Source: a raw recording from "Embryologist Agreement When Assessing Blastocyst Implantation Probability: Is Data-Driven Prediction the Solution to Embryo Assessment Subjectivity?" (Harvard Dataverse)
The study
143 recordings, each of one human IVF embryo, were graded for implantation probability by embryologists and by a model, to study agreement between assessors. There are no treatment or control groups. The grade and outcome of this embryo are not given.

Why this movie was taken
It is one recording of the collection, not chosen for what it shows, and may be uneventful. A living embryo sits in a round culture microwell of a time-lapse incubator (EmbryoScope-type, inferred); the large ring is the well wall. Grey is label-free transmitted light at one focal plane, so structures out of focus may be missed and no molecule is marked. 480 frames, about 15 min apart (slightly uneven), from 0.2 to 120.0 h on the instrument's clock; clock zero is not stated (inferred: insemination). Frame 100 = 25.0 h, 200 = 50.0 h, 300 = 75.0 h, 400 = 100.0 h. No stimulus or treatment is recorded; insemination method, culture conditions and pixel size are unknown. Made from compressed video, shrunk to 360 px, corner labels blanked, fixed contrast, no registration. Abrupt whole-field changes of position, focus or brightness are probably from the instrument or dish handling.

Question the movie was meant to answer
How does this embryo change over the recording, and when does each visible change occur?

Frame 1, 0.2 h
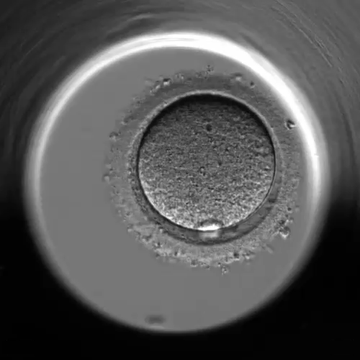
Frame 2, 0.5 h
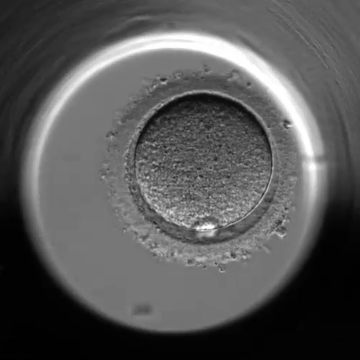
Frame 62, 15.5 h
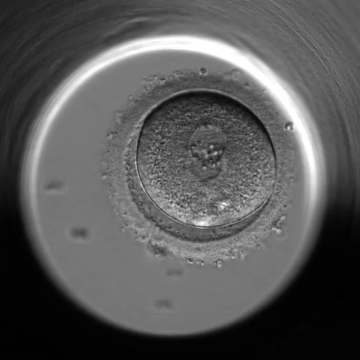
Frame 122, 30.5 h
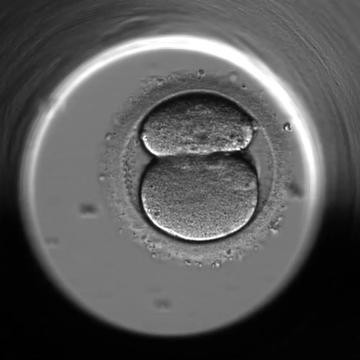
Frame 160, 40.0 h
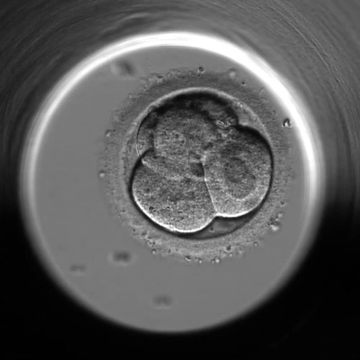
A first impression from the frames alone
The later protrusion site lies roughly a quarter turn from the initial polar body, as an ICSI puncture would. Seen: small beads on the outer zona keep nearly the same angular positions from the first hours to the expanded blastocyst, so the zona hardly rotates and its sites can be mapped back in time. On that map, the place where material emerges from about 101 h lies roughly 90-105 degrees (by eye) from the refractile body on the egg at 0.2 h. Established: ICSI needles are usually introduced about a quarter turn from the first polar body, and a narrow puncture can let cells herniate before the zona is thin. Inference: the exit is a remembered puncture, not a site the embryo chose. The notes suggested a puncture but did not use this geometry.

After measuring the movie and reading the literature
Embryo's exit lies quarter turn from polar body
The egg's coat barely rotated, so the spot where material squeezed out on day 4 can be mapped back to day 0, where it lies a little over a quarter turn from the polar body; a sperm-injection hole would fit, but this was not tested.

The tests that would settle this could not be run: the record gives no insemination method, only one focal plane was supplied, and no movie is labelled ICSI or IVF. The one direct test that could be run, looking for a needle track at the exit, found none at 0 of 2 exits.

A human embryo lies inside a coat, the zona. In ICSI a needle crosses it, usually a quarter turn from the first polar body. The first reader proposed that cells leaving this blastocyst at about 101 h used that hole.

The geometry is real. Eight zona beads followed from 0.2 to 100.7 h show no more than about 0.5 degree of rotation. The bleb is absent at frame 403 and present at 404. Its site, mapped back, is 106-111 degrees from the refractile body at 0.2 h, depending on the centre used, slightly beyond the reader's estimate. A second body appears beside the first by about 2 h, which supports calling it a polar body.

Could projection produce the angle? Partly. Both bodies are blurred; the true angle could be 82-121 degrees, and 31% of random directions fall within 18 degrees of 90. No averaging enters the exit measurement; frame averages were used only for the track search. Compression could hide a fine track.

Among three other movies, one gives an angle: HCWE_1000, about 84-92 degrees, with an exit away from its inner cell mass. A fine line crosses its zona at 0.4 h, but it lies about 8-13 degrees from the exit. RLOF_915 could not be measured and TQQO_432 shows no exit. So 2 of 2 measurable exits are within about 21 degrees of 90. Two embryos and a window chosen afterwards leave chance open.

Against a puncture in the main movie, the exit is also beside the cell cluster, where natural human hatching is said to be usual, and small projections are said to occur in IVF and ICSI embryos alike (PMC7015891). The bare egg suggests ICSI, but early denudation after ordinary insemination exists (PMC8967308).

Herniation through a small slit in ICSI blastocysts is already reported (cited in PMC8933899), and the injection geometry is standard (PMC12401136). What is left is the back-mapping of an exit to the polar body in two embryos; I found no paper doing this in ten open searches, and the source paper was not available. The angle is seen; the needle is inferred, at about 50%.

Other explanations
1) Natural hatching near the inner cell mass, about 30%. For: the main exit is beside the cell cluster on the left, and PMC7015891 cites that natural human hatching is usually close to the inner cell mass. Against: HCWE_1000 exits away from its inner cell mass, but that is another embryo. Not excluded in the main movie. 2) Another weak spot or breach (sperm path, zona defect, denudation damage, undocumented assisted hatching), about 15%. For: the site maps to bead C, present from frame 1. Against: no visible opening; no handling event in the sampled frames. 3) Coincidence of angle: not a mechanism but cannot be excluded with 2 measured exits. 4) Artefact (debris or zona rotation), under 5%: rotation is at most about 0.5 deg and the bleb stays attached and grows at the same site over hours. 5) Conventional IVF with early denudation would refute the puncture: denudation 2.5 h after insemination is practised (PMC8967308), so a bare egg does not prove ICSI. Clock zero is also uncertain, because RLOF_915 shows a nucleus-like structure in its first hours.

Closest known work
Nearest opened: PMC8933899, human time-lapse; notes herniation of one or a few trophectoderm cells, says the injection pipette leaves a small hole, and cites Inoue 2019 for herniation via a small slit in some ICSI blastocysts. Same: the proposed mechanism. Differs: no mapping of the exit back to the polar body. Left as new: only that mapping, in 2 embryos. Inoue 2019 was not found in the open search and not opened. PMC12401136 (opened): bovine piezo-ICSI; polar body conventionally at 6 or 12 o'clock, injection at 3 o'clock. Same: geometry; no hatching site mapping in the passages read. PMC7015891 (opened): mouse hatching site relative to inner cell mass; cites human hatching near it, and small trophectoderm projections in both IVF and ICSI embryos, which weakens small blebs as a sign of ICSI. PMC6814755 (opened): primate ICSI site relative to cleavage, not hatching. PMC8967308 (opened): early denudation in IVF, used for a rival. PMC9867417 (opened): ICSI review; nothing on exit sites in the passages read.

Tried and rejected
First bead tracker drifted, replaced. First line score did not find the line visible in HCWE_1000, so its output was discarded; the second found it but with many false lines. The apparent match of the HCWE_1000 line to its exit failed on measurement (about 8-13 deg apart). HCWE_1000 rests on only four landmarks, with fitted rotation from -2.1 to +2.9 deg. A short outer spike at about 50 deg in the main movie was considered as a needle mark: about 35 deg from the polar body and not crossing the zona. RLOF_915 angle abandoned: no polar body in focus.

